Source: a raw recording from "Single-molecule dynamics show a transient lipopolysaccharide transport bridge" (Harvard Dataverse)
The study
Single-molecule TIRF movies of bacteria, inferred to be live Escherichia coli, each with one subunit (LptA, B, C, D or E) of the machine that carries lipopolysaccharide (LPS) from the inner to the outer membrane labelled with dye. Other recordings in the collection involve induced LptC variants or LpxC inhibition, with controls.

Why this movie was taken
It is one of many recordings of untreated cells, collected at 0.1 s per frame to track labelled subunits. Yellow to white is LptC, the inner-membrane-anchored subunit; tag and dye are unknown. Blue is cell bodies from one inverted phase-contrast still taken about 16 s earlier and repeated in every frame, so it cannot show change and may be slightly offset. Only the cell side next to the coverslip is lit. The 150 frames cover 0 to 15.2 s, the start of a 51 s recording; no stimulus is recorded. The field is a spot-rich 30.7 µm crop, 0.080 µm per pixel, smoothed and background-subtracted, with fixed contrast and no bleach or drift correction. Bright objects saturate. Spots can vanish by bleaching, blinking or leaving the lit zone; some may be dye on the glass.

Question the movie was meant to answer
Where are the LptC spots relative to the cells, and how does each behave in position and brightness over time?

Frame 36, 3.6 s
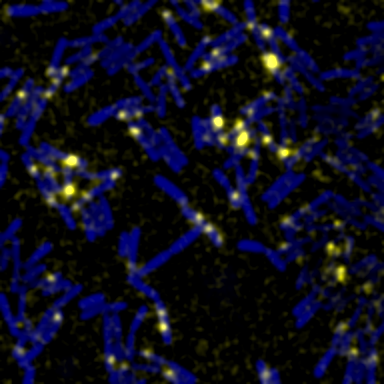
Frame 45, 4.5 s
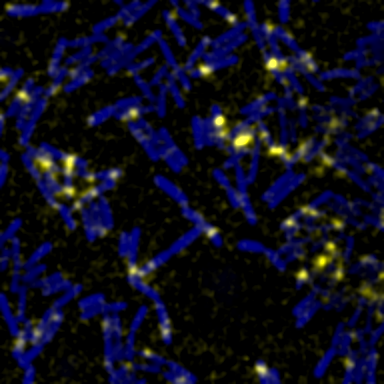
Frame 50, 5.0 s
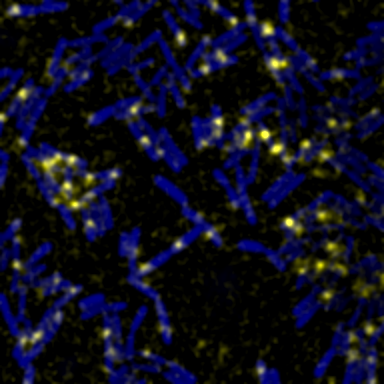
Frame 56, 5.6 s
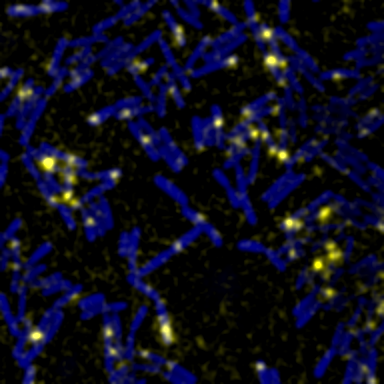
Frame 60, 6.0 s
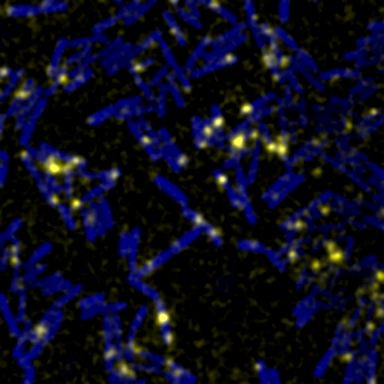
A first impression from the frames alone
LptC refills the same place in the upper cell group at least three times. Seen: a saturated LptC spot sits at almost one place at about 3.2-5.6 s, again at 7.3-7.8 s and again at about 13.0-15.2 s. The positions agree to a few tenths of a micrometre by eye. Between these bouts the signal there spreads, streaks along the cell or moves a little. The notes treated each bout as a separate gathering. Inference: freely meeting molecules should crowd at different places each time, so a return to one place suggests a lasting feature of that cell. This could be a fixed cluster of export machines, confined membrane, a pole or septum, or simply stacked cells that put more membrane in the lit zone.

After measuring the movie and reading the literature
LptC crowds one cell patch three times
Glowing LptC proteins brightened one small patch of a bacterial cell group three times in 15 seconds, but a few proteins wandering in so small a space can do this by chance, and these recordings cannot show whether a lasting capture site is there.

LptC is anchored in the inner membrane and joins LptA and outer-membrane LptDE in the bridge that carries LPS. If bridges reformed at one address, LptC light should return there. The test that could show this, with a membrane dye or a second colour on LptDE, cannot be run on these data.

What is seen: at one site in one movie, three bright bouts occupy frames 29-57, 65-82 and about 134-150. Their centres lie within about 0.18 um, with too little drift to matter. Two quiet stretches in bouts 2 and 3 agree to about 0.03 um, and a dim spot is found beside the bouts both before and after the first two. Most of the light is not one compact spot: the bouts are wide, and separate spots merge and part. The last 0.8 s looks like a single spot.

The reader argued that freely meeting molecules should crowd at a different place each time. In so short a rod they need not. Free-diffusion simulations gave three or more episodes in 150 of 320 runs, nearly as often as with a trap (179 of 320). Yet the movie's tight concentration together with three episodes appeared in 38 of 320 free runs and 149 of 320 trap runs. Taken alone, the site leans towards a trap. It was, however, chosen by eye from a movie with 55 bout sites, where a one-in-eight event is expected somewhere (inference).

Whole-movie dwell returns are mixed. With chronically occupied sites removed, the main movie has 60 returns after more than 1 s against 59.8 expected; with them kept, 187 against 144.5. Bout 1 is not scored by this test. LptA, LptD and, weakly, two LptC movies keep an excess, which stuck dye or real capture would both give. Returns within 1 s exceed chance in all 6 movies, as blinking or broken tracks would (cause inferred).

Could the processing make it? Blur merges close spots into one, saturation flattens the bouts so they look alike, the two-dimensional view stacks overlapping rods, and the spot-rich 15 s excerpt favours crowded places. Frame repeats and drift do not explain it.

That randomly placed membrane molecules can look clustered is published for other cells (PMC11217499). The source paper could not be opened.

Verdict: a true observation. Chance crowding in a small patch is the likeliest cause (about 60%), but a lasting capture site or geometry cannot be ruled out, and the claim covers this one site only.

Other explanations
1. Geometry: overlapping rods or more membrane in the lit zone (about 18%). For: the phase image shows a wide rod where rods meet. Against: nothing measured. Untested without a membrane dye.
2. A lasting capture site, such as outer-membrane LptDE that LptC rejoins (about 12%). For: 149 of 320 trap runs against 38 of 320 free runs match the site; two stretches 0.03 um apart; returns after more than 1 s exceed chance in LptA (24 against 14.2) and LptD (7 against 2.5), and lean that way in LptC movies 1885 (53 against 42.2) and 3m (21 against 15.0). Stuck or blinking dye would give the same excess. Against: no excess in the main movie (60 against 59.8) or in LptC 1830 (10 against 8.8) once chronic sites are removed; that removal could also discard true capture sites.
3. Still dye that blinks, under passing molecules (about 5% as the sole cause, likely a contributor). For: the still spot at (218, 121) goes dark for about two frames and returns; returns within 1 s exceed chance in all 6 movies; the dim spot beside the bouts; the narrow end of bout 3. Against: the wide, wandering bouts 1 and 2.
4. Drift or repeated frames: rejected. The remaining 5% or so is for causes not listed.

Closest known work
Nearest opened: PMC11217499 (passages read). Random membrane molecules look clustered where there is more membrane; a membrane dye separates real from false clusters. Same: apparent hotspots without binding. Differs: human cells, super-resolution, and topography rather than a few crossing spots. Left as new: only one example in an LptC movie, with no cause established.
PMC6120080 (passages read): bacterial membrane proteins in microdomains with varied diffusion. Differs: Bacillus subtilis, and no repeat filling of one site in the passages read.
PMC12498426 (passages read): transient contacts between bridge domains. Differs: in vitro.
PMC10092561 (abstract only): Tat translocation sites assemble briefly. Differs in system.
PMC8727689 (word search only, no match).
PMC10842706 (source; could not be opened).

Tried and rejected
Drift and repeated frames as causes.
A first diffusion simulation gave 3 or more bouts in 80 of 80 runs but was too bright and too loose; the matched versions replace it. They draw the rod outline and light level from the same movie.
Three episodes as evidence for a trap: rejected, because free and trap runs hardly differ (150 and 179 of 320).
Dwell returns with a wide null and no site exclusion gave 1.5-9-fold excesses. The excess in the main movie vanishes only after removing chronic sites, so it is weak evidence for chance. LptA, LptD and partly two LptC movies keep an excess.
Searches found no repeat-site report for Lpt proteins.

